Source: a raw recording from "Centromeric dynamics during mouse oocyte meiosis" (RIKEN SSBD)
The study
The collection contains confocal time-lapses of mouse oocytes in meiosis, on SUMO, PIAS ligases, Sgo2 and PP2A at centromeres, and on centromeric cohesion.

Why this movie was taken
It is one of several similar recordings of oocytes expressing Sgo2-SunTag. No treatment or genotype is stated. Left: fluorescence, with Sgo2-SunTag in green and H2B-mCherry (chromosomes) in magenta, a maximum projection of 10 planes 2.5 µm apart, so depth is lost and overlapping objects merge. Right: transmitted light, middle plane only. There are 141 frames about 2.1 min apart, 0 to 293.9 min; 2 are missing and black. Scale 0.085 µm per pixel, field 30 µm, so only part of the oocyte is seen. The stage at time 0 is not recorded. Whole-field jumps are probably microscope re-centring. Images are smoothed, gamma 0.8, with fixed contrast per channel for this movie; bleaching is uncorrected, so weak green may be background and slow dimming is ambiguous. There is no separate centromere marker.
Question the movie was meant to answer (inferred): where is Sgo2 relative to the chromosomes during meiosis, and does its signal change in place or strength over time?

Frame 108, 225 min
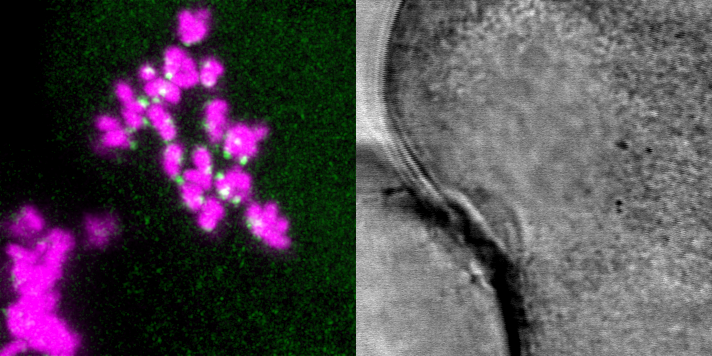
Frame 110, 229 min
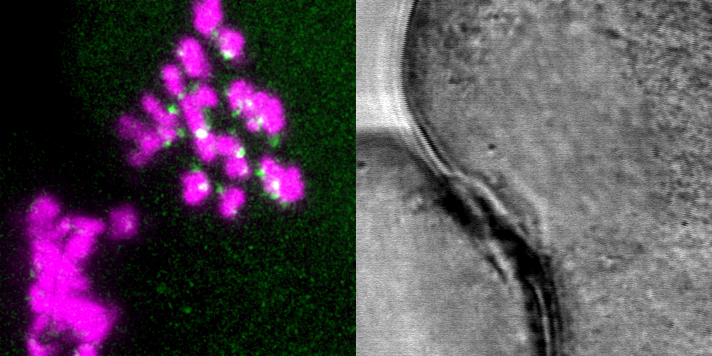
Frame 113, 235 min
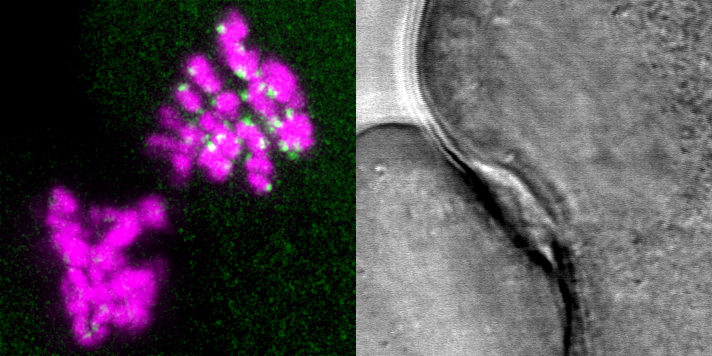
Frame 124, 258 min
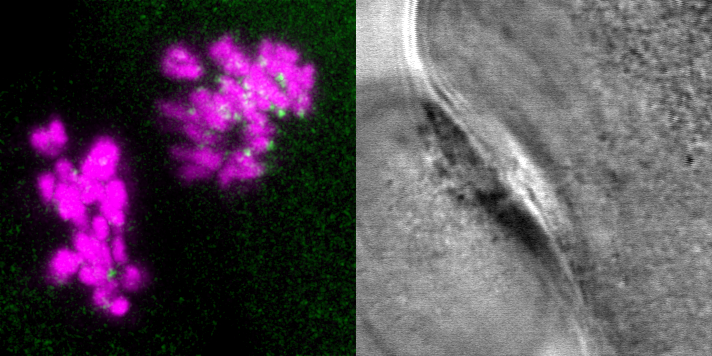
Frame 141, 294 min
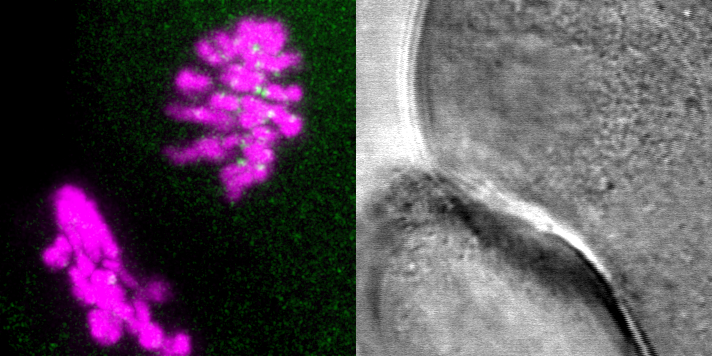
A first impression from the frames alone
Polar-body chromosomes stay condensed but carry only a few Sgo2 foci. Frames: the polar-body set has strong H2B, stays condensed to 294 min and shows only sparse foci, clearest in a small one at 248-260 min, while the oocyte set carries many. Strong H2B shows these chromosomes are well imaged, which argues against depth alone. Inference: the polar body may inherit little Sgo2 or translation capacity, or lack recruiting kinase activity. Its diffuse reporter signal also looks lower, so low availability of reporter is possible.

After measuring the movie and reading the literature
Polar body regains only weak Sgo2 spots
In all three oocytes where both chromosome sets could be compared, chromosomes in the discarded polar body carried much dimmer spots of tagged Sgo2, a protector of chromosome cohesion, than those kept in the egg, and in the two movies that followed the polar body the spots vanished at division and came back weakly about 80-90 minutes later; the cause is untested.

Not testable here: why the polar body is dim. Nothing in these movies changes protein supply or kinase activity, native Sgo2 was not imaged, and there is no centromere marker.

When a mouse oocyte first divides, half its chromosomes go into a small cell, the polar body. The reader saw that these stay compact but carry few spots of Sgo2, the protector of centromeric cohesin. The difference is real in 3 of 3 oocytes with both sets in one image. Polar-body spots have 0.26 of the oocyte strength in the main movie (34/34 frames), 0.07-0.11 in L1 and 0.20 in L7. H2B is as bright and sharp in the main movie's polar body, so gross defocus is not the reason; in L1 it is blurrier. 'Few' is better read as 'dim': a noise-scaled threshold finds 22 spots against 32, without correction for false positives.

Two movies followed the polar body. Sgo2 leaves the chromosomes at anaphase I and returns 37-41 frames (about 80-90 min) later, as the clumped chromosomes spread apart, at under half (L7) or about half (L16, noisy) of its meiosis I strength, and then fades. In L4 and L1 the oocyte's own spots return after 36-37 frames. No polar body and its own oocyte were watched together at that moment, so a shared clock is inference. Fading is also seen in the L4 oocyte, so it is not special to the polar body.

The reader proposed low inheritance, low translation, low kinase activity or low reporter. The evidence is mixed. Free reporter is lower in the polar body in 3 of 3 oocytes, and in L4 spots are not weak for the reporter present (8.2 against 5.2). That favours short supply. But in L7 and L16 the spots were weak while free reporter was still near its meiosis I level, and in L1 they are weaker than free reporter predicts; that favours poor recruitment, perhaps through Bub1 and Mps1, which bring Sgo2 to oocyte centromeres (PMC5612927). Separating cytoplasm was about equal in L7 and L16 but already dimmer on the polar-body side in L1 and slightly in L4, so unequal inheritance remains possible. I put supply at 45% and recruitment at 35%.

Could the display have made it? A maximum projection can merge spots and raise noise, and an unknown black level can distort the diffuse values and ratios. They are unlikely to create a three- to tenfold gap in spot strength between sets in the same image. Bleaching may add to fading in L7 and L16, but the L4 polar body was off-screen for about 95 min and came back dim.

The source paper was not found. The passages read in four papers give no Sgo2 on polar-body chromosomes. Staining native Sgo2 and phospho-H2A in polar bodies at 90 and 180 min would separate supply from recruitment.

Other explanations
1. Weaker recruitment (Bub1/Mps1, H2A phosphorylation, Cdk1): about 35%. For: weak foci in L7 and L16 at meiosis-I-like diffuse signal; deficit in L1. Against: foci do form; L4 focus/diffuse is not lower.
2. Unequal inheritance of reporter at division: about 10%, not excluded. For: diffuse signal was already lower on the polar-body side in L1 (frames 4-6: 1.6, 1.1, 1.4 vs 1.9, 2.1, 3.0) and slightly in L4 (frames 55-57: 3.9, 3.6, 3.0 vs 4.4, 4.5, 4.9). Against: L7 was equal at frame 20 and L16 about equal at frames 21-24. Image edge and thickness affect these values.
3. Depth or focus: about 5% as main cause. L4 and L7 edge sharpness is 1.16 of the oocyte's; L1 is worse (0.77-0.88) and may contribute. H2B is red, so green loss with depth is not directly tested.
4. Bleaching of a small closed cell: about 5% as main cause. It may explain late decline in L7 and L16, where the polar body was scanned throughout. Against: the L4 polar body was outside the image from about frame 59 to 103 and still returned dim.
5. Dense H2B hiding green: not supported; green was measured alone.

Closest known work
Nearest opened: PMC5612927 (opened by keyword), Mps1/Bub1-dependent Sgo2 at mouse oocyte centromeres. Same protein and cell; the passages read concern the oocyte, with no polar-body Sgo2. Left as new: weak Sgo2 reporter on polar-body chromosomes, and its timed return.
PMC8013787 (opened by keyword): mNeonGreen-Sgol2 in live meiosis II oocytes; no polar-body measurement in the passages returned.
PMC12436617 (opened by keyword): cohesin protection and Sgo2/PP2A levels; polar body used as a stage in the passages returned.
PMC6680117 (opened by keyword): live H2B and CENP-C after anaphase I; calls the first polar body 'deteriorating'; no Sgo2 in the passages.
PMC7617652, PMC8967304, PMC12017502, PMC6168559 (abstracts only): SGO2 or polar body extrusion; no such comparison in the abstract.
None was read in full.

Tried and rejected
- First foci measurement gave NaN and infinite values; discarded, repeated in a check.
- A check returned nothing; rerun faster in a check.
- L16 foci counts unusable: background about equals chromatin counts; only null-subtracted excess was used.
- L1 frame 90 'polar body' row in a check is the oocyte plate cut by the dividing line; ignored.
- 'Only a few foci' as literal absence: not kept, since a noise-scaled threshold finds 22 vs 32 in L4, without a false-positive correction.
- My first draft called unequal inheritance unlikely and reporter shortage about 70%; withdrawn because L1 and L4 show early lower diffuse signal, and L7 and L16 foci are weak at meiosis-I-like diffuse signal.
- Late L7 frames (after about 122) not compared; little polar body is left in view.

